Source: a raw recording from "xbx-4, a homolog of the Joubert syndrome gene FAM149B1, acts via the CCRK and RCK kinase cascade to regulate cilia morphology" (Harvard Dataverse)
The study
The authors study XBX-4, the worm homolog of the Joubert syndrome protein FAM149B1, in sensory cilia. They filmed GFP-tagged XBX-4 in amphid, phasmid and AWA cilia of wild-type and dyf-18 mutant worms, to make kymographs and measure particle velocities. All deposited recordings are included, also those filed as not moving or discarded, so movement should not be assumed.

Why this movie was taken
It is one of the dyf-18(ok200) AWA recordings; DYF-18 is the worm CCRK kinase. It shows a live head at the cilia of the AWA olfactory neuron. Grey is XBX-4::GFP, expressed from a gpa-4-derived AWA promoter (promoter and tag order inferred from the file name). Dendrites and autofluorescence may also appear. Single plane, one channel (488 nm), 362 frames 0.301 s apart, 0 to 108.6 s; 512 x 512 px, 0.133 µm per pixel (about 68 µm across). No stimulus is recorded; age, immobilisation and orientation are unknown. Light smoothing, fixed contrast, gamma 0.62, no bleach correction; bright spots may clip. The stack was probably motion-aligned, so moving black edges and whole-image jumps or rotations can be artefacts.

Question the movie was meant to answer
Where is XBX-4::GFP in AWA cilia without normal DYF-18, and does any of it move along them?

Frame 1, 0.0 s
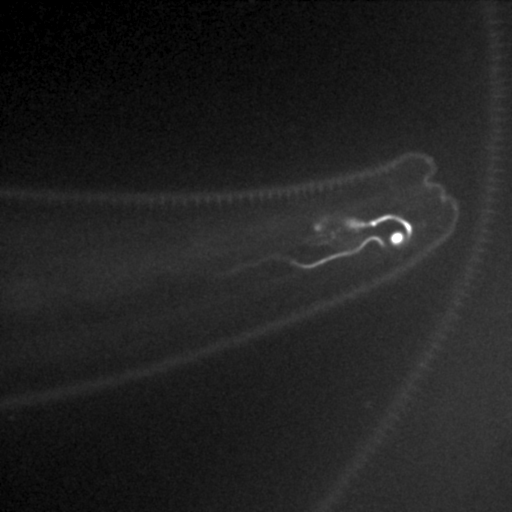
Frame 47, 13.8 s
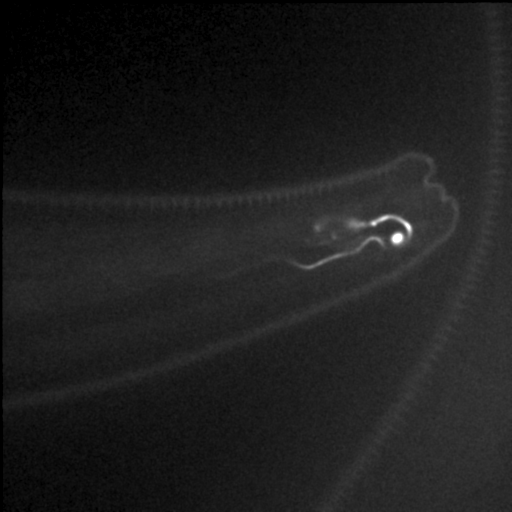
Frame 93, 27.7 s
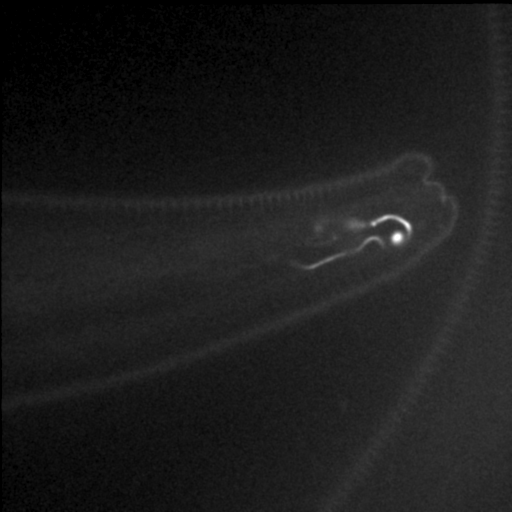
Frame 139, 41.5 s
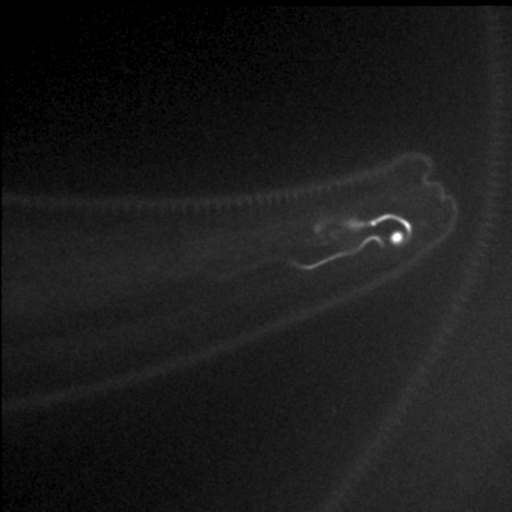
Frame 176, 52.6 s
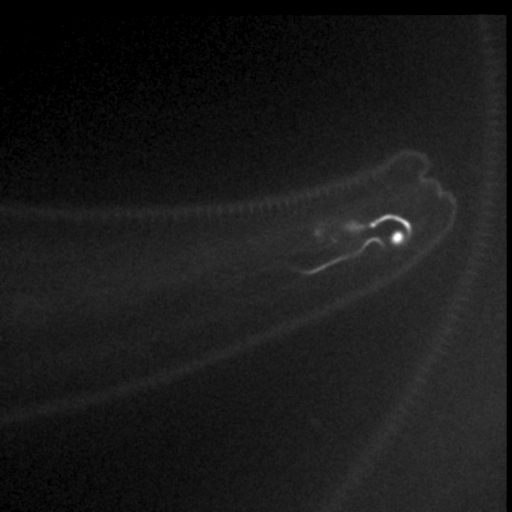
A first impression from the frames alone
AWA may bear one overlong, unbranched cilium that turns back at the nose and carries XBX-4 toward the body. Seen: a 7 µm hook leaves a fixed spot and arches around a round accumulation. A thin process begins about 1 µm from that accumulation and is traceable rearward for over 20 µm. Trains leave the spot along the hook and run rearward along the thin process, so both directions fit one outward path. Known: a wild-type AWA cilium branches near the nose, and DYF-18/DYF-5 signalling restrains cilium length. Inference: the two processes are successive parts of one recurved cilium, which would be a strong change in shape. The join is never seen. The thin process could instead be the AWA dendrite with dynein-driven traffic, or it could belong to the contralateral AWA, since both cells of the pair should express the transgene.

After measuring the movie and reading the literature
Overgrown smell-neuron cilium may U-turn at the nose
In three of four movies of worms lacking the kinase DYF-18, a thin process of a smell neuron runs from the nose back toward the body and carries the protein XBX-4 rearward, faster than near the cilium's base, as expected if an overgrown cilium had turned back, although the join itself was not proven.

Tests that would settle this claim are missing: there is no Z-stack, base marker or single-cell label, and the one test possible here, following train patterns across the turn, failed its own controls in the main movie and in 014, and was null in 007. What follows is a strong circumstantial case, not proof.

The AWA olfactory neuron normally ends in a tree-like cilium near the nose. In this dyf-18 animal the reporter shows a ciliary base, an arch toward the nose, a saturated round accumulation, and a thin line beginning 1-2 um away that runs toward the body. The line is strong for about 13 um and faint to about 23 um.

Trains leave the base along the arch at about 0.65 um/s, and trains run rearward along the thin line at about 1.65 um/s, stable in four separate windows. Alone, that difference could mean two different structures.

The sister movies favour one. In dyf-18_014 a process appears to leave a base bead, round the nose and run back about 28 um; in dyf-18_007 two limbs meet at a bright cap. In both, motion is away from the base and faster with distance: 0.65-0.7 to 1.65-1.85 um/s in 014, 0.55 to 1.3-1.45 in 007. The main movie fits 014 better than 007, which is still slow 10-15 um from its base. In all, 3 of 4 dyf-18 movies show a rearward process with motion away from the nose; dyf-18_000 does not. Neither of two wild-type movies shows such a loop, but wild-type movement was not measured, so an effect of DYF-18 on it is untested.

I put one recurved cilium at about 75%. The main rival is the other AWA lying in the same projection: single planes cannot exclude it, and the unseen join and speed jump are what it would predict. The dendrite rival is weaker, but my dendrite control was dominated by flicker. 'Unbranched' is not supported, since 014 and 007 carry extra filaments. Alignment and averaging could not create oblique tracks of stable speed, but projection could create an apparent loop, and focus could create the fading.

Long AWA cilia in this pathway are known; the closest paper opened is PMC9391949. The source paper could not be read, and its deposit includes the authors' own kymographs and velocities. What I did not find in print is the rearward course together with the rise in speed. Slow kinesin-II-containing trains giving way to faster OSM-3 trains would fit, but no motor was imaged. Next: Z-stacks with base markers in mosaic animals.

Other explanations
1. Process of the contralateral AWA seen in projection, about 17%. For: both AWAs should express the reporter, only one plane was filmed, the two parts move at different speeds and no join is seen. Against: no second base or swelling at the front of the thin process; two sister animals look like loops from one base. This rival cannot be excluded in any of the three animals. It includes an overlong contralateral cilium that itself turns back.
2. The thin process is the AWA dendrite with dynein-driven traffic, about 6%. Against: the hook has its own base and swelling elsewhere. The 014 dendrite kymograph shows no visible tracks, but its correlation was about 0.24-0.27 at every speed and direction, dominated by brightness flicker, so this control is weak. Width does not separate well: 014 rearward limb 0.50-0.57 um, near the turn 0.70-0.77, dendrite 0.67-0.86.
3. Retrograde IFT in another branch with a rearward base, about 1-2%. No such base is seen and counter-tracks are sparse.
4. Alignment, focus or splicing artefact, below 1% for the tracks, which stay oblique at stable speed in separate windows. The fading beyond 13 um could well be focus.

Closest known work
Nearest opened: PMC9391949 (Maurya and Sengupta 2022). Same: DYF-18 acts upstream of DYF-5 in AWA; loss of either is said to elongate cilia; the DYF-5 overexpression result is explained as inhibiting AWA elongation and promoting branching. Different: membrane-GFP stills, no U-turn described in the text read, no train speeds. Left as new: the rearward course with outward XBX-4 motion, and the rise in speed along it.
It cites Maurya et al. 2019, the likeliest place for overlong AWA cilia in dyf-18; not found in the open collection (searches 12, 25), not opened.
PMC3965213 (opened, passages): wild-type AWA cilium is tree-like.
PMC11593760 (opened, passages): AWA highly branched; ectopic branches from the base after IFT loss, a different structure.
PMC13126320 (opened, passages): xbx-4 regulates AWA cilium shape and length.
PMC11217292 (opened, passages): loss of DYF-5 linked to excessively long cilia.
PMC12237634 (opened, passages): cites Mul et al. 2025 on DYF-5 and train turnaround; that paper, PMC12086564, could not be opened.

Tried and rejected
Matching trains leaving the hook with trains entering the thin process: a first version was null. With measured speeds, hook end to thin start gave r = 0.44 at 12.3 s (above all 1000 nulls), but thin 5-11 um gave r = 0.25 (p 0.53) and the positive controls failed in the hook (p 0.93) and in the thin process (p 0.11). The 12.3 s lag would need a hidden path or a pause. In 007, one control passed (0.60, p < 0.001), one failed (p 0.57), and the match across the nose was null (0.19, p 0.96). In 014 the match across the turn (0.40, p 0.84) and the control (p 0.64) both failed. The one passing control means the 007 null counts slightly against a match, although the cap is saturating and dim stretches flank it. Overall: not counted as support.
Wild-type kymographs: line lay beside the structure; invalid. 014 dendrite speed test: flicker-dominated, weak. Thin process beyond 14 um: no reliable speed.

